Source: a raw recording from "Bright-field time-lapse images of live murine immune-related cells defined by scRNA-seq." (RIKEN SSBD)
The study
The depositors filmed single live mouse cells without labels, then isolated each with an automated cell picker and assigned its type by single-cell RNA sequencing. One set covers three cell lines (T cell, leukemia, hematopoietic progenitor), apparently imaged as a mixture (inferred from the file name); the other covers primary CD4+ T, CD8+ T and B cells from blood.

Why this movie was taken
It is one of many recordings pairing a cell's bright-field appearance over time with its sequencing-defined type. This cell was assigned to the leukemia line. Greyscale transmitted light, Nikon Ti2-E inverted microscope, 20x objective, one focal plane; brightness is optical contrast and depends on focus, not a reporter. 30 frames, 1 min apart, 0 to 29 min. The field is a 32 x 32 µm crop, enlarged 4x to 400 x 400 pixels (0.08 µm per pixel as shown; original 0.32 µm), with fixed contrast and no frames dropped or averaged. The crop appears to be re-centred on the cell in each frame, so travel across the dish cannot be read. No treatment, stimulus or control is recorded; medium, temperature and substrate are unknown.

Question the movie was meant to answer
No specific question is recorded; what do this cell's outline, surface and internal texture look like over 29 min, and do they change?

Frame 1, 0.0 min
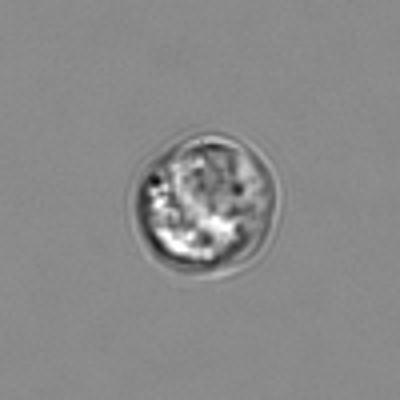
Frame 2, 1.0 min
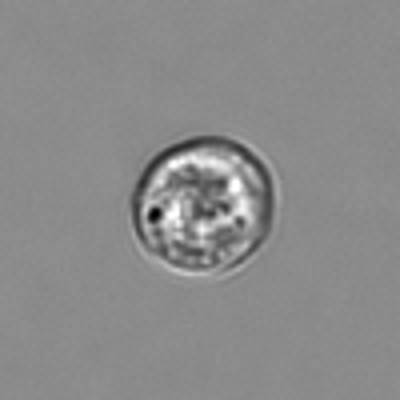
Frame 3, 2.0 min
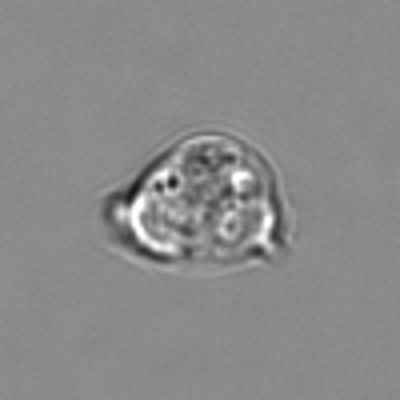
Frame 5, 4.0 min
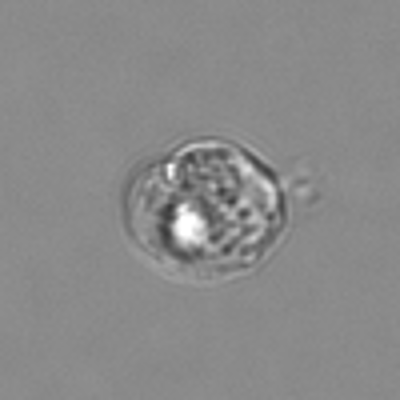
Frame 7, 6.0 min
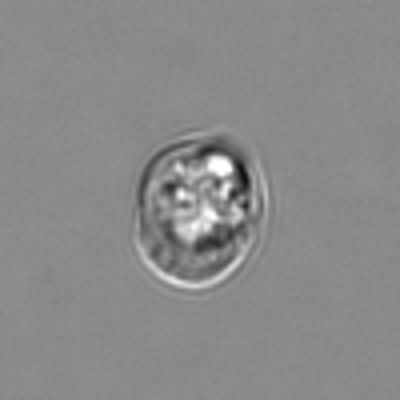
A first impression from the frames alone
A dark body keeps its sector almost throughout while the surface is rebuilt around it. A strongly dark body, sometimes a pair, lies on the same side of the cell at 0–3, 5, 7–8 and 10–27 min. It is bright, weak or ambiguous at 4, 6 and 9 min. This extends the summary, which claimed one sector only from 16 min with a similar body at 10–13 min. Over the same time the outline changes completely from minute to minute, and from 16 min most tails form roughly opposite the body. Inference: the cell has an internal axis, perhaps a centrosome-anchored organelle cluster, a lipid droplet or a vacuole, that predates its visible polarity. Gaps in tracking mean that several bodies could stand in for one.

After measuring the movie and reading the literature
Dark cluster ends up opposite the cell's front
In one leukemia cell, dark material is found mostly on one side for half an hour, and in the second half the cell usually pushes out on the other side, but whether that side was set in advance could not be shown.

This is one cell, without labels or z-stack, and the test most needed by the idea of a preset axis came out against it: before 16 min the automatic protrusion lies opposite the dark body in only 2 of 11 frames.

The dark material itself is real. In 83-93% of 30 frames a leading dark spot lies in the upper-left sector, against about 59% by chance. The excess survives rotating the frames in blocks of five, but is borderline in blocks of ten (p=0.01 to 0.07). It holds in all 14 late frames, while the early part passes one test (p=0.016) and fails a stricter one (p=0.21). The appearance changes from small dots to a comma to a cortical patch, so one persistent object is not shown.

From 16 min the broad dark spot lies opposite the protrusion in 12 of 13 frames, falling to 8 and 4 with finer detectors. Other dark spots and the brightest spot do not oppose the tip, so this is not true of all cell texture. Frame-by-frame co-variation is not established: p=0.002 with by-eye tips that were not blind, 0.025 with automatic tips at the broad scale, about 0.4 at the other two.

The depositors' re-centring hides travel, but the background pattern restores it, with exact five-frame closure and the same last shifts from four half-fields. The cell mostly jitters; in the last two of 29 steps it moves 2.8 and 4.4 micrometres broadly to the protrusion side. The 'tail' is therefore probably the front, and the dark body at the rear. Two steps are thin evidence and stage or dish motion could contribute.

Processing is an unlikely cause of the sector: frames were not averaged and other movies do not share it. Enlargement, one focal plane and one-minute sampling could, however, merge several bodies or rim folds into one apparent body.

The nearest opened paper, PMC9763939, shows vesicles gathered in the uropod of leukemic B cells; PMC8184920 shows the same for lysosomes in polarised dendritic cells. In PMC12457651 the front opens near the centrosome, so a centrosomal reading does not simply fit. What remains new is only the weak hint that the side was occupied beforehand.

Of five other movies, none repeats the combination convincingly: 0 of 3 leukemia movies, one of them untestable, and a T-cell score contaminated by a neighbour. Shorter runs in one sector occur elsewhere. I commit to an ordinary rear-side cluster in this one cell, at about 50%; its identity and cause are untested.

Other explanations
1. Passive geometry: heavy or thick contents stay in the round body while a thin protrusion extends. For: opposition appears only when the cell is elongated. Against: weaker dark spots and bright spots do not oppose the tip. About 25%; also compatible with the main explanation.
2. Different bodies, out-of-focus cortex or rim folds. For: size and shape change, opposition falls from 12 to 4 of 13 at the finest scale, the patch in frames 26-28 is cortical, sampling is once a minute, three frames lack the body. Against: an interior dark spot shifts gradually in frames 11-25 (by eye). About 20% for the whole, likely for part of the early segment.
3. Centrosome-anchored axis that sets polarity. Untested. In CEM T cells the front opens near the centrosome, the reverse of what is seen here. About 10%.
4. Shading or crop artefact. Other movies do not share the sector; registration closes exactly. Under 3%.
5. Single lipid droplet or vacuole. Bright-field at one plane cannot separate it from a cluster.

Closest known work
PMC9763939 (opened, passages), the nearest: human leukemic B cells under confinement gather labelled endocytic vesicles in the uropod, and the authors discuss centrosome positioning there. Same: rear cluster in a leukemic line. Differs: human, confined, labelled, many cells. 
PMC8184920 (opened, passages): lysosomes perinuclear in non-polarised dendritic cells, peripheral and at the uropod in polarised ones. Same rear position; different cell, labelled. 
PMC12457651 (opened): CEM T cells polarise along an axis related to the centrosome, with the cortex opening near it (mean 59.7 deg, median 37.5 deg, n=60). Same idea of a preset axis; opposite sign, chemokine-triggered, labelled. 
PMC13503823 (abstract only): endo-lysosomes at the uropod of migrating T cells. 
PMC9179490 (abstract only): centrosome rearward of the nucleus in Dictyostelium.
Left as new: only that a label-free dark cluster is seen on one side before polarisation in one mouse leukemia cell, which is weakly supported.

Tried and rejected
Darkest-pixel detector: picked the rim in several frames (e.g. 1, 3, 15, 16, 23, 24); replaced. First run of the occupancy test returned nothing; rerun. Untrimmed outline tips failed with detached rings or flanges (e.g. 14, 28); tighter mask used. By-eye tips were not blind, so automatic tips are now the main count. Claim that body and tip co-vary: withdrawn, since automatic tips support it at only one of three scales. Claim that locomotion always opposes the body: rejected; mean cosine with the body was 0.10 before 15 min, -0.16 for 15-27 min, and -0.77 only in the last two steps. Positive T-cell score: rejected after overlay. Claim that the cell turns little: withdrawn, rotation was not measured. Slow net drift was not read as migration, because dish or stage motion cannot be excluded.

